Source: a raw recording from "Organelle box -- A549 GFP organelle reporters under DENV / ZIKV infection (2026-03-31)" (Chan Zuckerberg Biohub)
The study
Live A549 human lung adenocarcinoma cells, each well carrying one GFP-tagged organelle marker, were imaged in 3D every 6 h on a spinning-disk confocal in two uninfected wells, one Dengue-infected well and one Zika-infected well. With this marker there are 17 uninfected fields (wells A3, B3), 9 Dengue (C3) and 9 Zika (D3).

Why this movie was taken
It is one uninfected control field, well B3, in a collection made to compare organelles with and without virus; it was not chosen for what it shows. Left panel: GFP-tagged EEA1, a marker for early endosomes, as a maximum projection that may not span the whole cell depth, reduced in size, gamma 0.7, fixed contrast, brightest parts may saturate. Right panel: label-free phase of the same field, one plane, reconstructed from brightfield. No channel reports infection, and the predicted nucleus and membrane channels are not shown. Scale 0.352 µm per pixel. Only 4 frames, at 0, 6, 12 and 18 h after the first frame, so cells can move, divide or detach unseen between frames. No correction for bleaching, drift or focus was added. Fields of one well may overlap and are not independent replicates.

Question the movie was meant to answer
Without virus, what do the EEA1-GFP signal and the cells look like over 18 h, and does either change, as a baseline for the infected wells?

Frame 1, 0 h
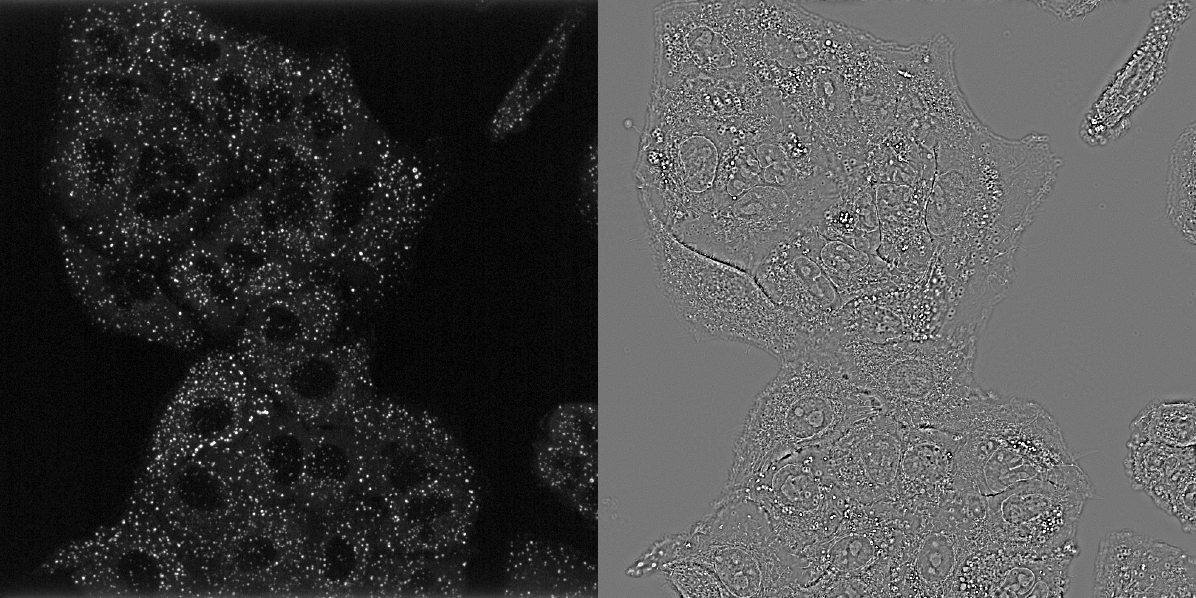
These A549 cells are lung epithelial cells that constantly internalise membrane, receptors and fluid. From other work, new endocytic vesicles gain Rab5 and the lipid PI3P, which together recruit EEA1 from the cytosol. EEA1 is a long coiled-coil tether that helps early endosomes capture and fuse with incoming vesicles and each other, before cargo is recycled or sent toward lysosomes. Dengue and Zika viruses generally enter by endocytosis, so this uninfected field asks how much the compartment and the cells vary without virus.

At the start, the cells form a cohesive island of two lobes joined by a neck about 70 µm wide, with a few separate cells nearby. They look healthy: spread, with clear nuclei and nucleoli in phase, and thin lamellae at free edges. EEA1-GFP marks well over a thousand mostly separate puncta throughout the cytoplasm, over a faint haze that is probably unbound EEA1; nuclei are largely excluded, and the few puncta over them probably lie above or below in the projection. The thin lamella on the upper lobe holds few endosomes, but a few large, just-resolved ones sit at its base. Cells differ in punctum brightness, perhaps through expression level or thickness. A cell at the neck's outer edge holds the densest population, and bright endosomes line its border with the next cell, possibly reflecting local uptake or crowding there.

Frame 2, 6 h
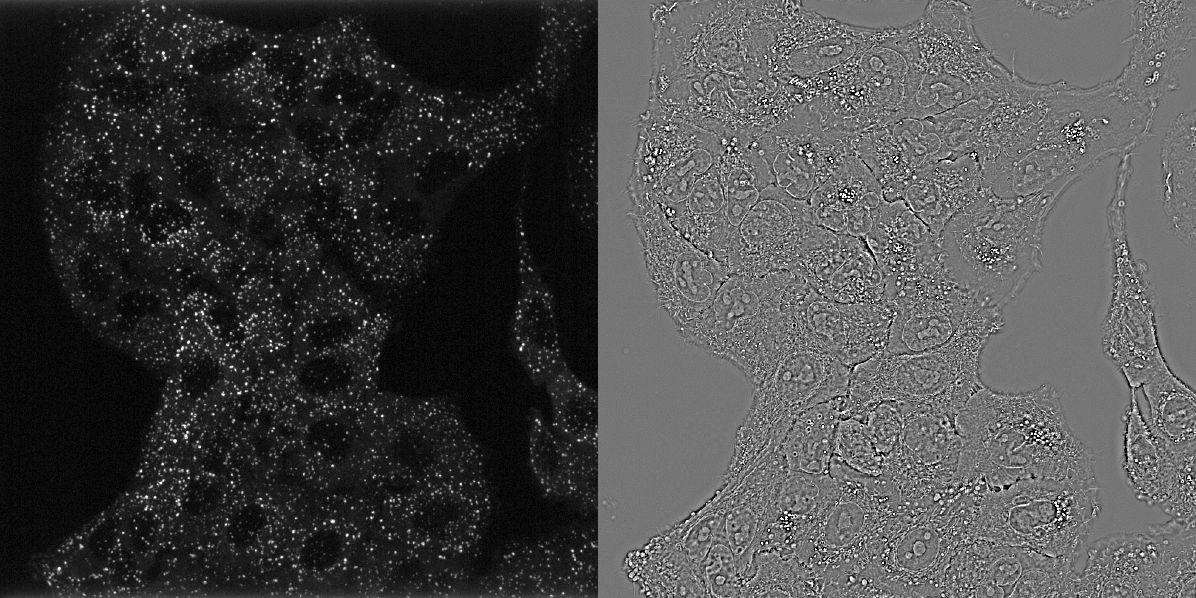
The island stays cohesive while its cells migrate and re-spread, and the early endosomes move with them without an obvious change in form. Cells now cover about 72% of the field, up from about 61%, and the neck has widened from about 70 to 80 µm. From the upper lobe, cells reach out as a wide arm that meets a neighbour beyond the former gap, and the lower lobe's thin margin has begun to touch the cells beside it. Across the gap, where a compact cell group lay, an elongated cell now sends a long thin process toward the arm. Actin-driven protrusion probably powers this, but 6 h gaps prevent tracing individual cells, and divisions could have been missed.

EEA1-GFP still marks many separate puncta at much the same density per cell area and over a similar faint haze, arguing against large-scale endosome clustering or loss of EEA1 from membranes. Endosomes now populate much of the new arm, while its thin margin stays sparse. The bright row along the lower-lobe border is gone, so that arrangement was temporary, whereas the neck's outer edge remains dense in endosomes. The few large endosomes at the base of the earlier upper-lobe lamella are also no longer evident; they may have matured, fused, divided or moved. Such turnover belongs in the uninfected baseline.

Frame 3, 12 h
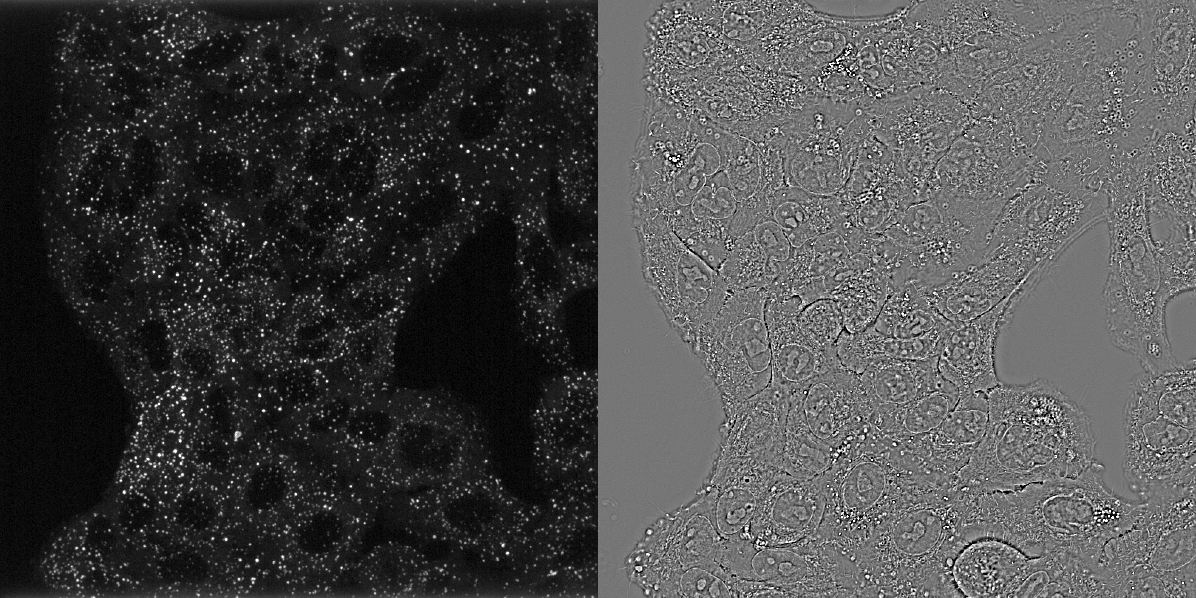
The cells are closing free space and joining into a more continuous sheet, which now covers about 83% of the field. The arm from the upper lobe has widened and merged with its neighbours, filling most of the gap above it. The lower lobe's contact with the neighbouring cells has extended, nearly enclosing the largest remaining cell-free space. A slender cell beside the arm seems to have exchanged its thin process for a broader contact. Migration, spreading and probably proliferation could all contribute. One cell low in the sheet has a rounded, sharply outlined border; it may be preparing to divide or be loosely attached, but no chromosomes settle this.

The early endosomes remain discrete puncta over a faint haze, at an unchanged density per cell area, so EEA1 recruitment persists as contacts change. The spread cells of the arm carry well-spaced puncta, some bright, while the neck's outer edge still holds the densest, brightest population, as it has since the first frame even though cells there have rearranged. Lasting differences in expression or thickness may explain this better than a brief burst of uptake; it shows how strongly uninfected cells vary within one field. In the lower lobe, one unusually bright endosome of about 2 µm is just resolved as a ring, so enlarged endosomes occur here too.

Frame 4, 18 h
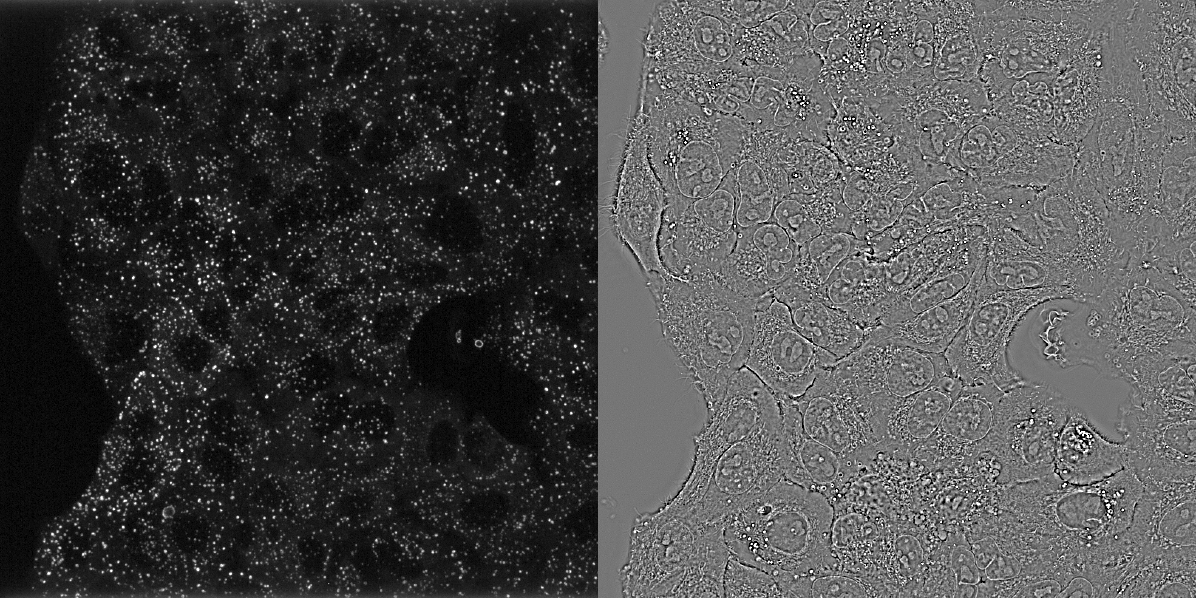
The cells have nearly completed a continuous sheet, covering about 90% of the field. Cells on both sides have advanced into the enclosed gap, leaving a small hole with a curved margin, while an elongated cell now bulges from the island's outer edge. Migration and spreading probably drive this, helped by a rise in number: in the part of the field the island first occupied, nuclei have gone from about 29 at 0 h to about 47, by division or by cells moving in. The rounded cell low in the sheet is no longer evident; whether it divided, spread or left is unknown, but a thick, sharply outlined cell now sits at the hole's edge.

From across the hole, one cell pushes a very thin lamella into it, with a folded crest near its front that is probably a membrane ruffle, though debris lying there is possible. Just behind the crest, EEA1-GFP coats a ring about 2 µm wide around a phase vacuole. In other cells, ruffles close into macropinosomes [PMC5018483] that later acquire EEA1 [PMC8590015], so this cell is probably taking up fluid as it advances. A second ring, nearly 4 µm wide, surrounds a vacuole beside a nucleus in the lower lobe; it may be a macropinosome that moved inward or a swollen endosome. Elsewhere EEA1-GFP stays in discrete puncta, and the neck's outer edge remains rich in endosomes, though less strikingly. Enlarged EEA1 vacuoles can therefore occur without virus, though one field cannot say how often.

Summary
A549 cells continually internalise membrane and cargo, and EEA1 tethers incoming vesicles to early endosomes, where cargo is sorted for recycling or degradation. A punctate EEA1-GFP signal therefore reports EEA1 held on endosome membranes, but not the rate of uptake. At 0 h the cells form a two-lobed island with a few separate neighbours, and well over a thousand early endosomes fill their cytoplasm, most densely at the neck's outer edge. By 6 h the neck has broadened, a wide arm from the upper lobe reaches a neighbour, and the lower lobe touches the cells beside it; endosomes populate the arm but remain sparse at its thin margin. By 12 h the cells have joined around a remaining gap. By 18 h a nearly continuous sheet leaves only a small hole, into which one cell extends a thin, probably ruffling lamella with an EEA1-coated vacuole behind the ruffle; a larger one lies beside a nucleus elsewhere. Migration and spreading probably drive closure, with more cells through division or arrival. Throughout, early endosomes stay mostly separate puncta while individual arrangements turn over.

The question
This movie answers the question largely for one field. In all four frames, EEA1-GFP marks discrete, dispersed puncta over a faint haze, at about 60 detected puncta per 1000 µm² of cell area each time, with no field-wide clustering, enlargement, dimming or loss of EEA1 from membranes. The cells do change: they cover about 61, 72, 83 and 90% of the field, and nuclei in the island's part of the field rise from about 29 to 47. Three other uninfected fields, from both wells, likewise spread while punctum density stays nearly constant, at about 43 to 57 per 1000 µm², so fields differ more than times do. Infected wells should therefore be compared per cell or per cell area and at similar crowding. Small changes in punctum size or brightness need more care, since projection depth and focus are uncontrolled, and this movie alone cannot show any virus effect.

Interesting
1. At 18 h an EEA1-coated ring about 2 µm wide surrounds a phase vacuole just behind a folded crest on a thin lamella, and another nearly 4 µm wide lies beside a nucleus. They may be macropinosomes, formed as ruffles close, or swollen endosomes. The phase matches are convincing, the identity uncertain, and the crest could be debris. Fluorescent dextran uptake with an actin marker, imaged every few minutes, could separate these.

2. The neck's outer edge is richer in endosome signal than the rest of the field in all four frames, about 1.5 to 1.9 times the median, though cells there rearrange; a bright row along one cell–cell border at 0 h is gone by 6 h. Inherited differences in expression, or cell thickness, could explain the lasting patch, and local uptake or transport the brief row. The patterns are clear, the causes unknown. Tracking cells every few minutes with full-depth 3D counts, a membrane marker and labelled transferrin would test this.

3. The island's side of the gap is smoothly concave at 12 and 18 h, which suggests tension, perhaps from an actomyosin cable, while the cell opposite advances by a thin lamella at 18 h. The shapes are clear, the mechanism a guess, since lamellae pulled between anchored cells could curve similarly. Actin and myosin imaging, laser cutting of the margin and myosin inhibition would distinguish these.

